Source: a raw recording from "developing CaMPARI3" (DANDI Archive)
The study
CaMPARI is a fluorescent calcium sensor that violet light converts permanently from green to red while calcium is high. Its fluorescence also dims reversibly on binding calcium, so its sign is opposite to GCaMP. The authors compared CaMPARI1 and candidate variants in mice by two-photon imaging of the living visual cortex.

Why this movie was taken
It is one of many recordings made to compare variants. Mouse phpV14-1 (age P60D) expresses CaMPARI1 variant 14 from a PHP.N-capsid virus injected retro-orbitally. Imaging was at 950 nm, 130 µm deep by the recording's name, during visual stimulation of unrecorded type and timing. Left: fluorescence (darker when calcium rises). Right: same area, fall below each pixel's 85th percentile in this clip, in units of estimated noise (black 1, white 10). The clip has 150 frames over 0-59.6 s, about 0.4 s apart, each averaging 12 raw frames. It is a 172x172 px crop of a 512x512 field, enlarged 2-fold; scale unknown. Crop and excerpt were placed using the authors' traces, so are not random. Images are smoothed; motion and bleaching are uncorrected. Faint flickering mottle on the right is noise; movement, bleaching, stray light or vessel shadows can also show. The picture may be rotated or mirrored.

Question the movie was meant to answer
Does fluorescence of this variant change during visual stimulation, and if so where, when and how strongly relative to noise?

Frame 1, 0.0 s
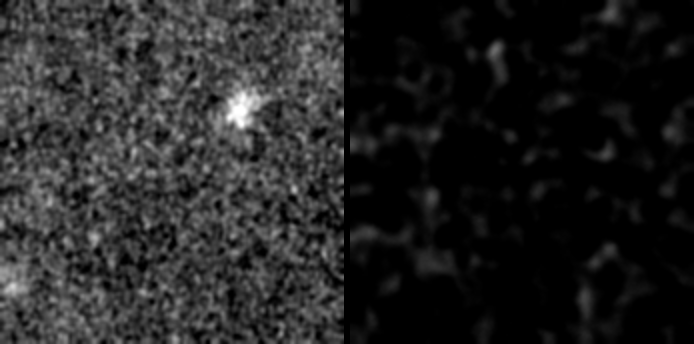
This is the upper visual cortex of a living mouse, about 130 µm down, where layer 1 gives way to layer 2/3 and scattered cell bodies sit in a dense felt of dendrites and axons. The virus has made some cells produce the CaMPARI1 variant. When a visual neuron fires, voltage-gated channels let calcium in; calcium-loaded calmodulin in the sensor then grips its partner peptide and dims the fluorophore. Pumps and exchangers later clear the calcium, and fluorescence should recover. The recording therefore tests the sensor's reversible dimming, with activity appearing as a loss of light; permanent conversion would need violet light, which is not described here.

One strongly expressing cell stands out, with a compact, irregular body and perhaps a short process on one flank, probably a neuron, although its type cannot be told from this frame. A fainter source lies at the edge of the field, and the grainy background probably mixes weak neuropil fluorescence with photon noise. The bright cell shows no coherent drop in the dimming map, so its sensor is near its own upper level, consistent with low calcium. Its brightness alone cannot prove rest, because expression level also sets it. The scattered faint patches look like noise.

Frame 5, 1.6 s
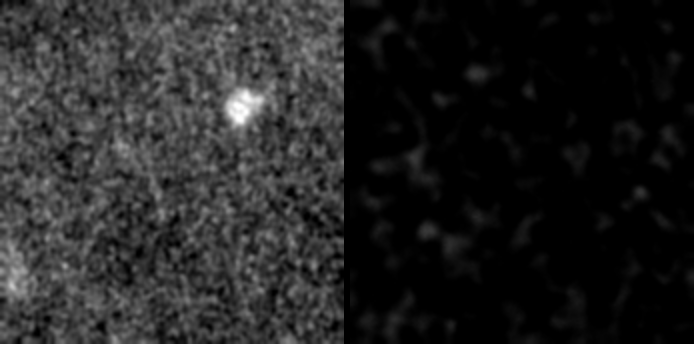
The strongly expressing cell shows no calcium response over these 1.6 s. Its body stays bright and the dimming map stays dark over it, so its CaMPARI1 probably remains mostly in the bright, low-calcium state. A burst of spikes would be expected to dim the whole body together and leave it dim for several frames as calcium cleared. A few isolated spikes could still pass unseen if they bind too little sensor to exceed the noise.

The short flank extension shows again, which makes a stubby proximal dendrite more plausible. The fainter source at the field edge also persists, so it is probably a real weakly expressing or out-of-focus cell. A thin faint line now crosses the neuropil between the two; it may be a neurite shifted slightly into focus, but it barely exceeds the grain. The map's changing patches follow no cell, so there is no sign of a visual response yet.

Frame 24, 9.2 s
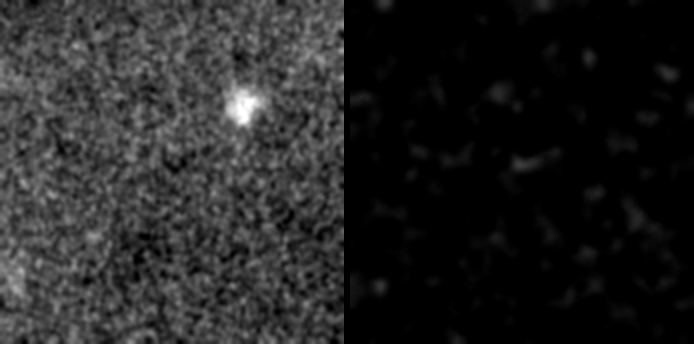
The strongly expressing cell may report one brief, small calcium rise in these seconds. Its body loses light from 4.8 s, is lowest at 5.2 s, about a fifth below its usual excess over the surrounding tissue, and is bright again by 6.4 s. A few spikes loading a small share of the CaMPARI1 could do this, and the neuropil as a whole does not dim at the same moment. The drop is nevertheless barely larger than the strongest cell-sized patches in empty neuropil, so noise or a slight movement of the cell remains possible, and I would not yet count it as a response.

Otherwise most of the sensor probably stays in the bright, calcium-poor state. The cell is even slightly brighter than usual at about 8.4 s, which fits low calcium or the body sitting better in focus. Without the stimulus timing, this quiet cannot be called a failure to respond.

The faint source at the field edge persists, supporting a weakly labelled or out-of-focus cell; its wavering brightness is mostly within its noise. The thin line suggested earlier as a neurite does not clearly return, so it was more likely grain.

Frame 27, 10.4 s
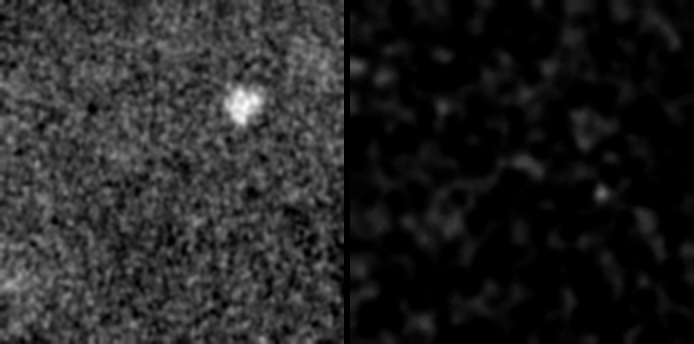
The tissue may be starting a weak, widespread loss of fluorescence. From 9.6 to 10.4 s, faint patches in the dimming map grow more numerous across the neuropil, and the strongly expressing cell's core looks slightly less bright, with a weak patch over one edge of its body. If this is calcium, many small dendrites and axons would be active together, as visual drive or a change in arousal can produce in cortex, each binding only a little sensor. Slight axial movement or a drop in excitation or detection would also dim everything together, and these frames cannot separate the two.

The cell itself still shows no convincing response: a somatic calcium rise should dim the whole body, not mainly one edge, which fits noise or a small shift better. The streak persisting in nearby neuropil follows no recognisable cell or process, and smoothing can prolong noise. The diffuse change is near the noise, so it becomes an event only if it strengthens.

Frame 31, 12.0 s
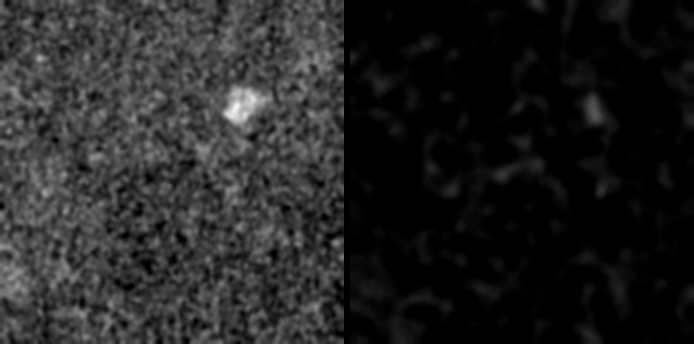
The strongly expressing cell loses light just after the neuropil does, so a small calcium rise in the cell now has to be weighed together with a change across the whole field. The neuropil dimming of 10.4 s bottoms out at 10.8 s, when the field is about 2% below its recent level, and has mostly recovered by 12.0 s. The cell falls from 10.8 s and is lowest at 11.6 s, about a fifth down, with a compact dimming patch on its body stronger than any cell-sized patch in the neuropil.

Shared synaptic input reaching many dendrites and axons, followed by a few spikes in this cell, would give that order, and slow calcium clearance or sensor unbinding would keep the body dim while the neuropil recovers. The core loses more than the rim, which a simple sideways shift would not do.

The size is modest, however. The body's outline also changes a little and its flank extension shows more clearly, so a small focal movement affecting the whole field, with this cell returning last, could produce the same sequence.

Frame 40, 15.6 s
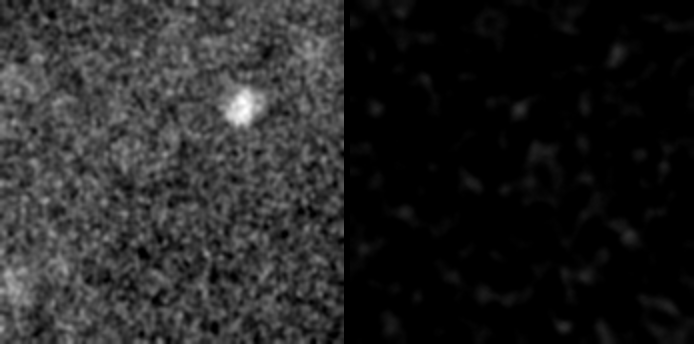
The strongly expressing cell drifts back toward its bright, calcium-poor state, but unevenly. The deeper dimming seen at 11.6-12.0 s has more than halved by 12.8 s; the body then dips again slightly, to about 14% down near 14.0 s, and is still just under a tenth down at 15.6 s. Calcium extrusion and slow sensor unbinding after a few spikes could leave such a tail, with a second small burst behind the shoulder. Weak dimming on the map lies mostly along the lower edge and flank from 13.2 to 14.4 s, however, which suits a slight tissue movement at least as well, so I would not call it a clear response.

The faint source at the field edge carries a weak dimming patch in or beside it from 12.8 to 13.6 s, and looks bright again at 14.4 s. If it is a cell or bundle of neurites, a brief calcium rise is possible, though its low signal makes this tentative. The remaining neuropil shows no strong coordinated dimming.

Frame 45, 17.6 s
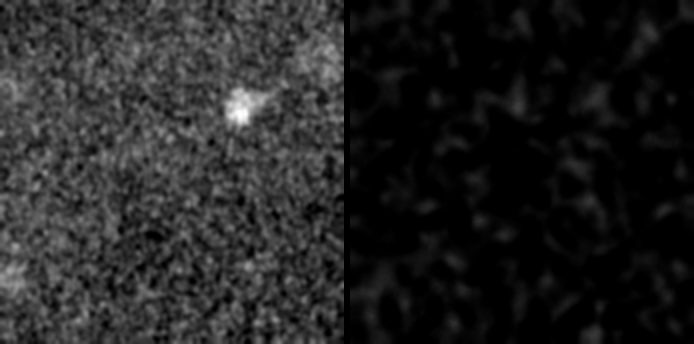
The tissue has probably shifted slightly relative to the focal plane, and this explains the new changes better than calcium does. The strongly expressing cell stays bright and compact through 16.8 s with no dimming on its body, consistent with low calcium. Then, at 17.2-17.6 s, its body looks smaller while a tapering process emerges from its flank, pointing toward a faint source at the nearby field edge, which also brightens slightly. A calcium rise should dim CaMPARI1, not reveal a process, so a dendrite coming into focus as part of the body leaves it is more likely. The process's return strengthens the case for a stubby proximal dendrite.

Weak dimming meanwhile spreads through much of the neuropil by 17.6 s, and one faint patch overlaps the cell. Shared synaptic activity, perhaps visual drive or arousal, could do this, but the simultaneous change in the cell's outline favours movement. The cell's patch is no stronger than those around it, so I would not call it a somatic response.

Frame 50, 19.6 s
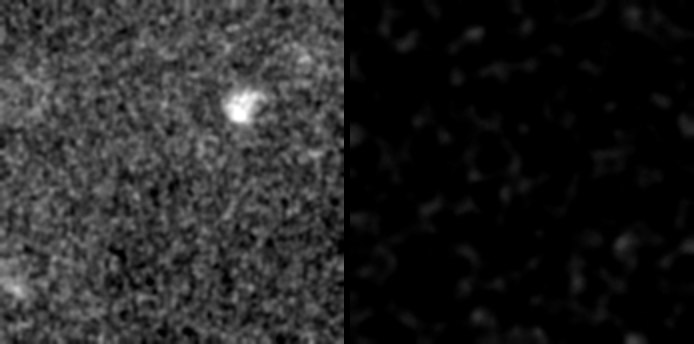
The tissue probably settles back toward its earlier focal plane, undoing much of the shift suspected at 17.6 s. The strongly expressing cell is dimmest at 18.0 s, nearly a fifth below its usual excess over the surrounding tissue, but the loss lies mainly on the side of the body bearing the process, while the core changes little and the tapering process itself shows clearly. From 18.4 s the body fills out again and the process shortens to a stub, leaving the cell broad and bright by 19.2-19.6 s with almost no dimming on it. The hazy source beyond the process tip does not fade with the process, so the two need not lie in the same plane.

A small calcium rise clearing over about a second could also restore CaMPARI1 fluorescence and cannot be excluded. It would not easily explain a body that loses one side as its process becomes clearer. Weak dimming across the neuropil is deepest at the same moment and clears over the same second, which fits a shared shift better than a response of this cell alone.

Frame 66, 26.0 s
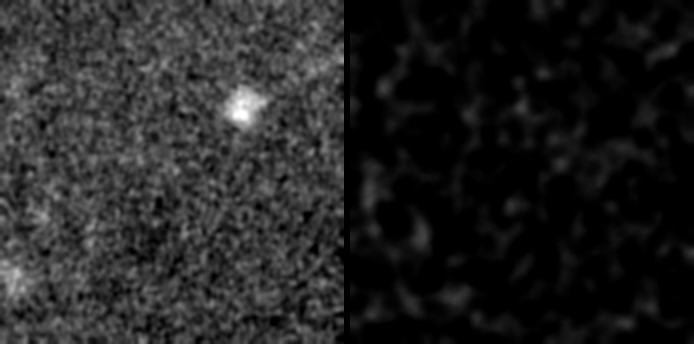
The strongly expressing cell stays quiet for these six seconds, or at least fires too little for this variant to report. Its body remains bright, with no dimming patch settling on it, so most of its CaMPARI1 is probably still calcium-poor. A patch at 24.8 s lies beside the body rather than on it. Small changes in the body's outline and flank stub come without a matching loss of light, so they suggest noise or slight movement.

At 26.0 s, weak dimming becomes more widespread in the neuropil, including near the faint source at the field edge, but spares both that source and the bright cell. Many axons and dendrites receiving shared input could do this without making this cell spike. However, the previous frames shown, at 24.8 s, were nearly clear, and similar weak rises at 10.4 and 17.6 s soon faded, so a small focal shift or a brief dip in detected light is at least as likely. Only persistence would favour calcium.

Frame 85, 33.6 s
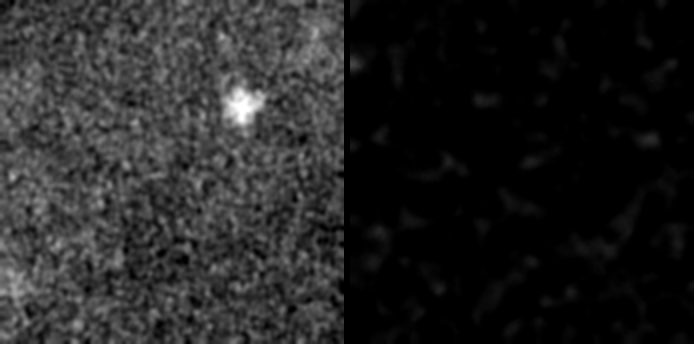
The strongly expressing cell dims briefly together with the surrounding neuropil, so this is not a convincing calcium response of its own. After staying bright to 30.4 s, its body falls quickly, is lowest at 31.6 s at about 17% down, and is full and bright again by 33.2-33.6 s with almost no dimming. A few spikes could briefly load some CaMPARI1 with calcium, yet the whole field loses light over the same two seconds and patches of similar strength appear in empty neuropil. A small focal shift, a dip in detected light or shared activity would all do this. The flank stub keeps its place, consistent with a proximal dendrite.

The neuropil dimming seen at 26.0 s has faded by 27.2 s, returns at 31.2-32.4 s and clears by 33.6 s. Shared synaptic input could recur like this, but so could small tissue movements. The edge source becomes more diffuse after 27.2 s without a matching dimming patch, which suggests focus more than calcium. A steadily darker neuropil area is probably a vessel shadow or sparse expression, because it does not stand out as dimming.

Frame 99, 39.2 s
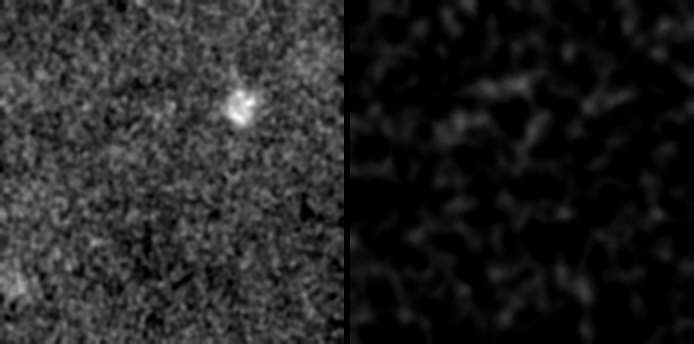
The neuropil loses light across the field at 39.2 s, in the broadest dimming of this interval. The map was nearly clear at 33.6 s and held only scattered, shifting patches through 38.0 s, so most of the change arrives within about 0.8 s. Calcium entering many axons and dendrites together, through visual drive or arousal, could dim CaMPARI1 this quickly. But the change remains weak against noise and respects no cell or process, so a small focal shift or a dip in excitation or detected light fits equally well. Bleaching alone should be more gradual.

The strongly expressing cell runs about 10-14% below its usual level from 34.8 to 36.4 s and is full again by 37.6-38.4 s. The drop is shallow and barely exceeds the neuropil's own patches, so a few spikes, noise or a change of outline could each explain it. From 38.8 s it dims again with the neuropil, reaching about 13% down at 39.2 s, with weak dimming toward its flank no stronger than in the neuropil. That argues against a somatic response of its own. The edge source becomes compact at 35.6 s, then diffuse again, probably through focus or noise.

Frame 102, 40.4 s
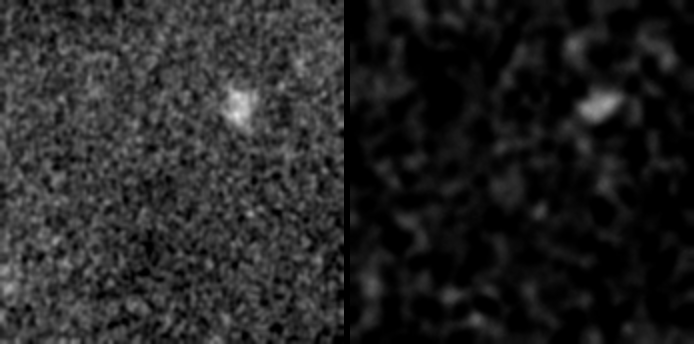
The strongly expressing cell now gives the best candidate for a calcium response so far. A weak streak along its body and flank at 39.6 s condenses onto the body at 40.0 s. By 40.4 s it is a compact patch well above anything in the neuropil, and the body has lost about a third of its excess over the surrounding tissue. If the cell has fired a burst, calcium is entering faster than it is cleared, and the calcium-bound share of its CaMPARI1 is growing over about 0.8 s.

The change is not confined to this cell. The neuropil dimming of 39.2 s persists and deepens to its strongest yet, across the whole field, the flank stub fades ahead of the body, and the edge source loses about half its light. Widespread synaptic activity that also drives this cell to spike would give that pattern, since neuropil signals in mouse visual cortex are known to rise and fall together over at least 200 µm (PMC5519560). A shift of focal plane or a loss of detected light would also dim everything together. The cell's fractional loss is far larger than the neuropil's, but thin or weak sources can lose much light through a small shift, so the edge source does not decide between them.

A sideways shift alone should brighten one side rather than dull the core. Whether the cell stays dim when its surroundings recover will be the useful test.

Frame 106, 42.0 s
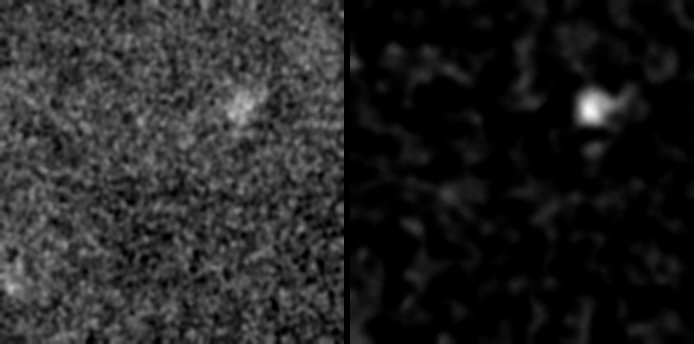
The strongly expressing cell is now probably in a real calcium response, although the tissue around it has not been still. Its dimming deepens to a floor at 41.6-42.0 s, where the body has lost about half of its excess over the surrounding tissue and the dimming patch nears the top of the noise scale at its core. A fall over about two seconds suggests a train of spikes, with calcium entering faster than pumps remove it, although slow sensor binding could also stretch a shorter burst. Core and rim lose about the same fraction, as expected if the sensor dims throughout the soma, and in other two-photon work cell bodies change intensity relatively little with axial shifts of a few microns (PMC7318612).

The neuropil dims with the cell at first. It reaches its deepest loss at 40.8 s, when the flank stub has almost vanished, and the edge source is down by about two thirds by 41.2 s. All three then start to regain light while the body keeps falling, and by 42.0 s they are well on the way back while the body is still at its floor. A loss of excitation or detected light common to the field cannot explain that lag. Shared input followed by spiking in this cell could, with calcium clearing faster from thin processes than from the soma.

Movement remains possible, because the dimmed cell sits slightly to one side of its usual place. Without stimulus timing, the response cannot be called visual.

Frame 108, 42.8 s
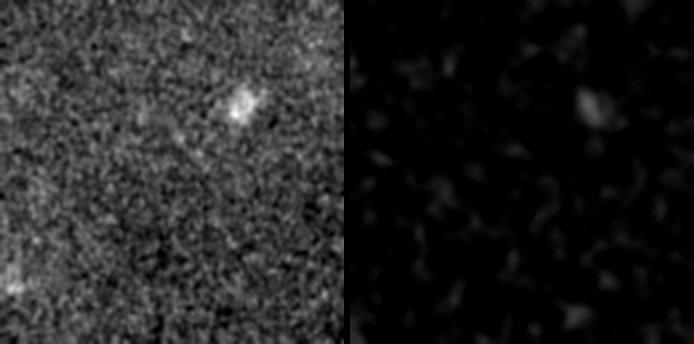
The strongly expressing cell is regaining its light, as expected if firing has stopped and pumps and exchangers are lowering calcium faster than it enters. CaMPARI1 would then release its calcium and return to the bright state. The body is still about 38% down at 42.4 s and 28% down at 42.8 s, so a little under half of the loss has been recovered. This reversal argues against bleaching or permanent loss of sensor as the main cause.

The time course suits a calcium transient: the fall to half depth took about 1.4 s to reach the floor, and the return to half depth is taking about as long. Clearance from the cytosol and unbinding from the sensor probably both slow it, since CaMPARI1 is known for slow kinetics (PMC6202339).

The flank stub is visible again while the body is still dim, as a thin dendrite that clears calcium quickly might be, and the edge source and neuropil are also close to their usual level by 42.4 s. The cell therefore stays dim after its surroundings have recovered, which favours calcium in this neuron over a field-wide loss of light. A local movement in which this cell returned last is not excluded.

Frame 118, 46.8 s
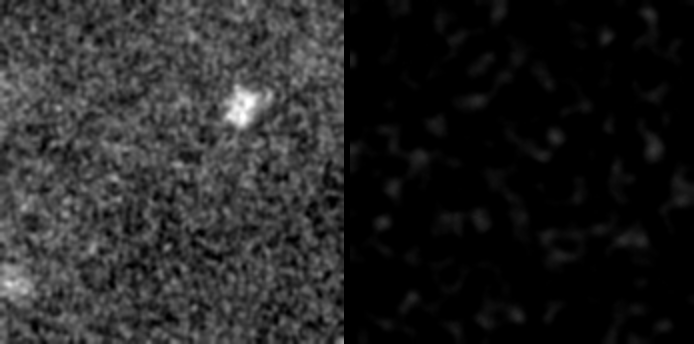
The strongly expressing cell completes its recovery gradually and then stays quiet. Its body is still about 23% down at 43.2 s and 16% at 43.6 s, when the last weak patch is leaving the dimming map, and about 9% down by 44.0 s. It then remains roughly a tenth below its usual level to about 45.6 s, before edging up to about 6% down at 46.8 s. A calcium transient cleared by pumps and exchangers, with sensor unbinding behind it, would leave this kind of tail, and no second burst large enough to register follows.

The near-return to the earlier brightness suggests the sensor was neither heavily bleached nor measurably converted, as expected for reversible dimming. The cell also regains its former place, which fits the end of a calcium transient but equally the end of a focal excursion.

The edge source is diffuse at 43.6-44.0 s and more distinct from 45.6 s, without a matching dimming patch. That suggests focus or noise rather than calcium. The neuropil shows only scattered, shifting patches, with no shared response.

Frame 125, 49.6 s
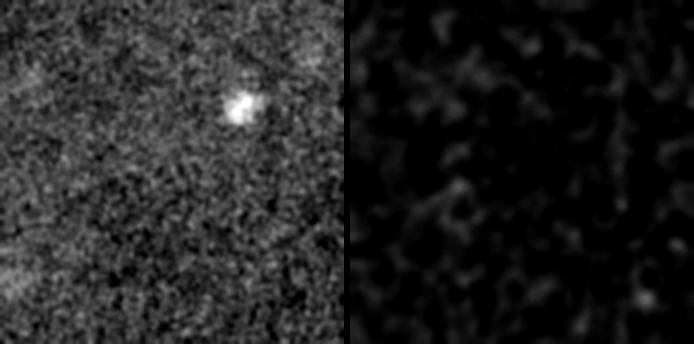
The neuropil is losing a little light again, while the strongly expressing cell stays quiet. Weak dimming is sparse through 48.0 s, then builds across much of the neuropil from 48.8 to 49.6 s but settles on no part of the bright cell's body. Synaptic drive reaching many dendrites and axons, without making this neuron fire a detectable burst, could do this.

A slow change of focal plane fits better. The edge source is distinct until 48.0 s and becomes diffuse by 49.6 s without a strong dimming patch, while the hazy source near the bright cell's flank, last noted around 17.6 s, becomes clearer from 47.6 s. Calcium would not readily make one dim source fade as another emerges. The bright cell's stub also shortens and its body becomes more compact without clear dimming. This shows that outline changes can occur without a deep somatic drop, but does not settle whether the event peaking at 42.0 s was calcium.

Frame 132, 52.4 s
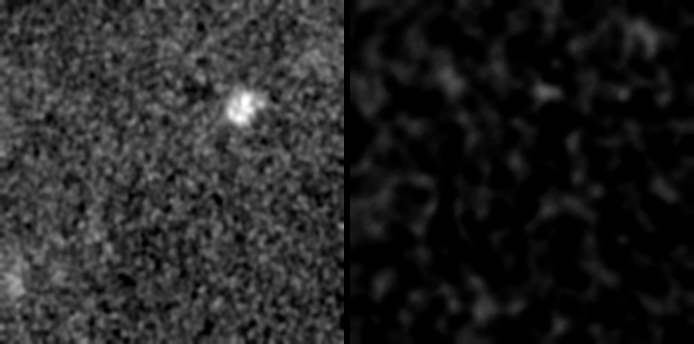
The strongly expressing cell remains quiet, or fires too little for this variant to report. Its body dips by about a tenth at 50.4-50.8 s, just after the neuropil reaches its own low at 50.0 s, and is full again by 51.6 s. No distinct dimming patch settles on it, so most of its CaMPARI1 is probably calcium-poor, and a dip this small is within its usual wavering. No second event like the one at 42.0 s has followed.

The neuropil dimming seen at 49.6 s clears by 51.2-51.6 s, then returns weakly at 52.0-52.4 s. Shared synaptic input could fluctuate like this, but the edge source becomes more distinct as the dimming clears and stays so as it returns, so focus alone does not explain both phases neatly; small changes in detected light or noise may contribute.

One compact spot in neuropil far from the cell stays faintly dim from 49.6 to 51.2 s, then fades. A small calcium-loaded neurite is conceivable, but no process is visible there and smoothing can prolong noise. A weak patch beside the hazy source near the bright cell at 52.0-52.4 s is equally uncertain.

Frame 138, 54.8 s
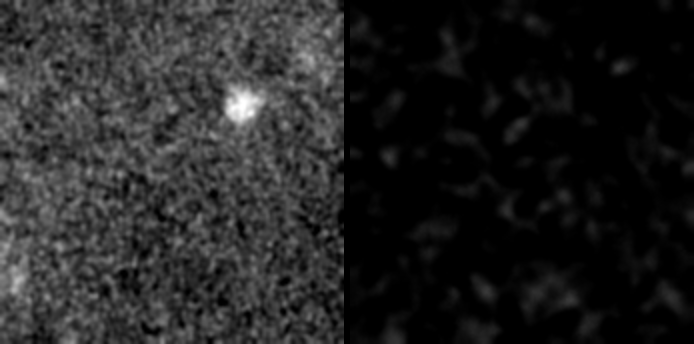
The strongly expressing cell shows no new calcium response. Its body stays bright, with no dimming patch settling on it, so most of its CaMPARI1 probably remains calcium-poor. The flank stub sharpens at 53.2-54.0 s, giving the body a wedge shape, while the body is about 8% down; it then softens into a rounder outline and is back at its usual level by 54.8 s. Because so small a loss is within its usual wavering and comes with a change of shape, a small change in which part of the cell is in focus explains it better than calcium.

The neuropil dimming of 52.0-52.4 s fades from most of the tissue by 54.0 s, too weakly to tell falling synaptic calcium from movement or a recovery in detected light. Some weak dimming lingers on the side away from the bright cell, where the steadily darker area also stands out more by 54.4-54.8 s. A vessel shadow shifting with the tissue could do both; local neurite activity is possible but follows no visible process. The edge source persists, faint and variable, without a matching dimming patch.

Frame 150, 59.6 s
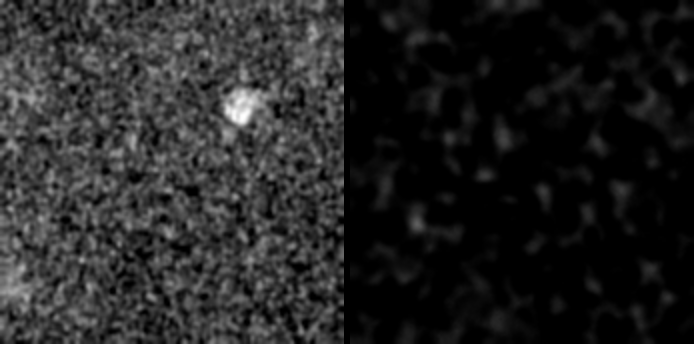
The strongly expressing cell ends the recording with no detectable calcium response in these last five seconds. It is at its brightest at 55.6-56.4 s, about a tenth above its usual bright level, then eases to just under a tenth below it by 59.6 s. The peak fits low calcium with the body well in focus, because the neuropil does not brighten with it. The later decline is within the map's noise, so slight movement or a little calcium could explain it. Its flank stub lengthens at 58.0-58.8 s and the body is rounder again by 59.6 s, which again suggests slight movement.

Weak neuropil dimming shifts between places without following any process. Its spread at 59.6 s comes with coarser grain everywhere, probably because smoothing has fewer frames at the clip's end, so I would not read it as synaptic activity.

Over the minute, only the event with its floor at 41.6-42.0 s stands far above noise. It is compatible with a burst dimming this variant in one cell, and its body stays dim after the neuropil recovers, but it began during the deepest field-wide dimming of the clip, so shared activity or a focal excursion may have contributed. Without repeats or stimulus timing, it cannot be called a visual response.

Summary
CaMPARI1 variant 14 reports firing in reverse: spikes admit calcium, calcium-loaded calmodulin dims the fluorophore, and light returns as pumps and exchangers clear the calcium. In this patch of upper visual cortex, one compact, strongly expressing cell, probably a neuron, stands out from dim neuropil and a faint edge source.

Through 38.4 s the cell stayed mostly bright, so its calcium was probably low. Brief losses of about a fifth at 5.2, 11.6, 18.0 and 31.6 s were at or only a little above the noise, and the last three came with weak neuropil dimming. From 39.2 s the cell and the whole field began to dim together. The cell fell to a floor at 41.6-42.0 s, about half of its excess over the surrounding tissue, was half recovered by about 43 s and was about 9% down by 44.0 s. A burst of spikes is the likeliest cause, though a focal excursion remains possible. The cell then stayed within about a tenth of its usual level to 59.6 s, with no obvious lasting loss.

The neuropil dimmed weakly at times, most deeply at 40.8 s. These dips are real changes of a few percent in the field's light, but the movie cannot say whether they are shared activity, movement or detected light.

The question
The movie answers this partly. Fluorescence clearly changed in one place: the strongly expressing cell's body, with its flank stub. The drop grew from 39.6 s, approached the top of the noise scale (10 noise units) at its core at 41.6-42.0 s, and reversed over 42.4-44.0 s. The frames at 33.6 and 48.0 s show the bright state on either side. No other change in this cell stood far above noise.

The movie does not show that vision caused the drop: stimulus timing is missing, the event occurred once, and movement was uncorrected. The drop also began during the deepest field-wide dimming of the clip, when the edge source lost about two thirds of its light. Because the excerpt was chosen using traces, one event per minute says nothing about typical response rates or the variant's sensitivity.

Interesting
1. The cell's fall and recovery were about equally slow, each taking about 1.4 s between half depth and the floor. Large dips in cells of other recordings of this variant took 1.2-2.0 s to fall from half depth and 1.2-4.0 s to return to it, apart from slower drifts in one clip. This may reflect sustained firing, slow calcium clearance or slow sensor kinetics. I am confident of the timing, not its cause. Simultaneous electrical recording would separate these.

2. The flank stub faded before the body and returned while the body was still dim. A thin proximal dendrite, with more membrane per volume, could load and extrude calcium faster. Confidence is low, because a slight movement can also hide a thin process, and its outline changed at other times without deep dimming. Fast, motion-corrected imaging of soma and dendrite across repeated events would test it.

3. The neuropil and edge source dimmed with the cell but recovered about a second sooner. Shared input that drove this cell to spike could do this; neuropil in mouse visual cortex is known to fluctuate coherently over at least 200 µm (PMC5519560). Other recordings of this variant also show field and cell dimming together. Confidence is moderate in the order, low in the cause. A calcium-insensitive fluorophore, timed stimuli, and pupil and running records would separate activity from movement.

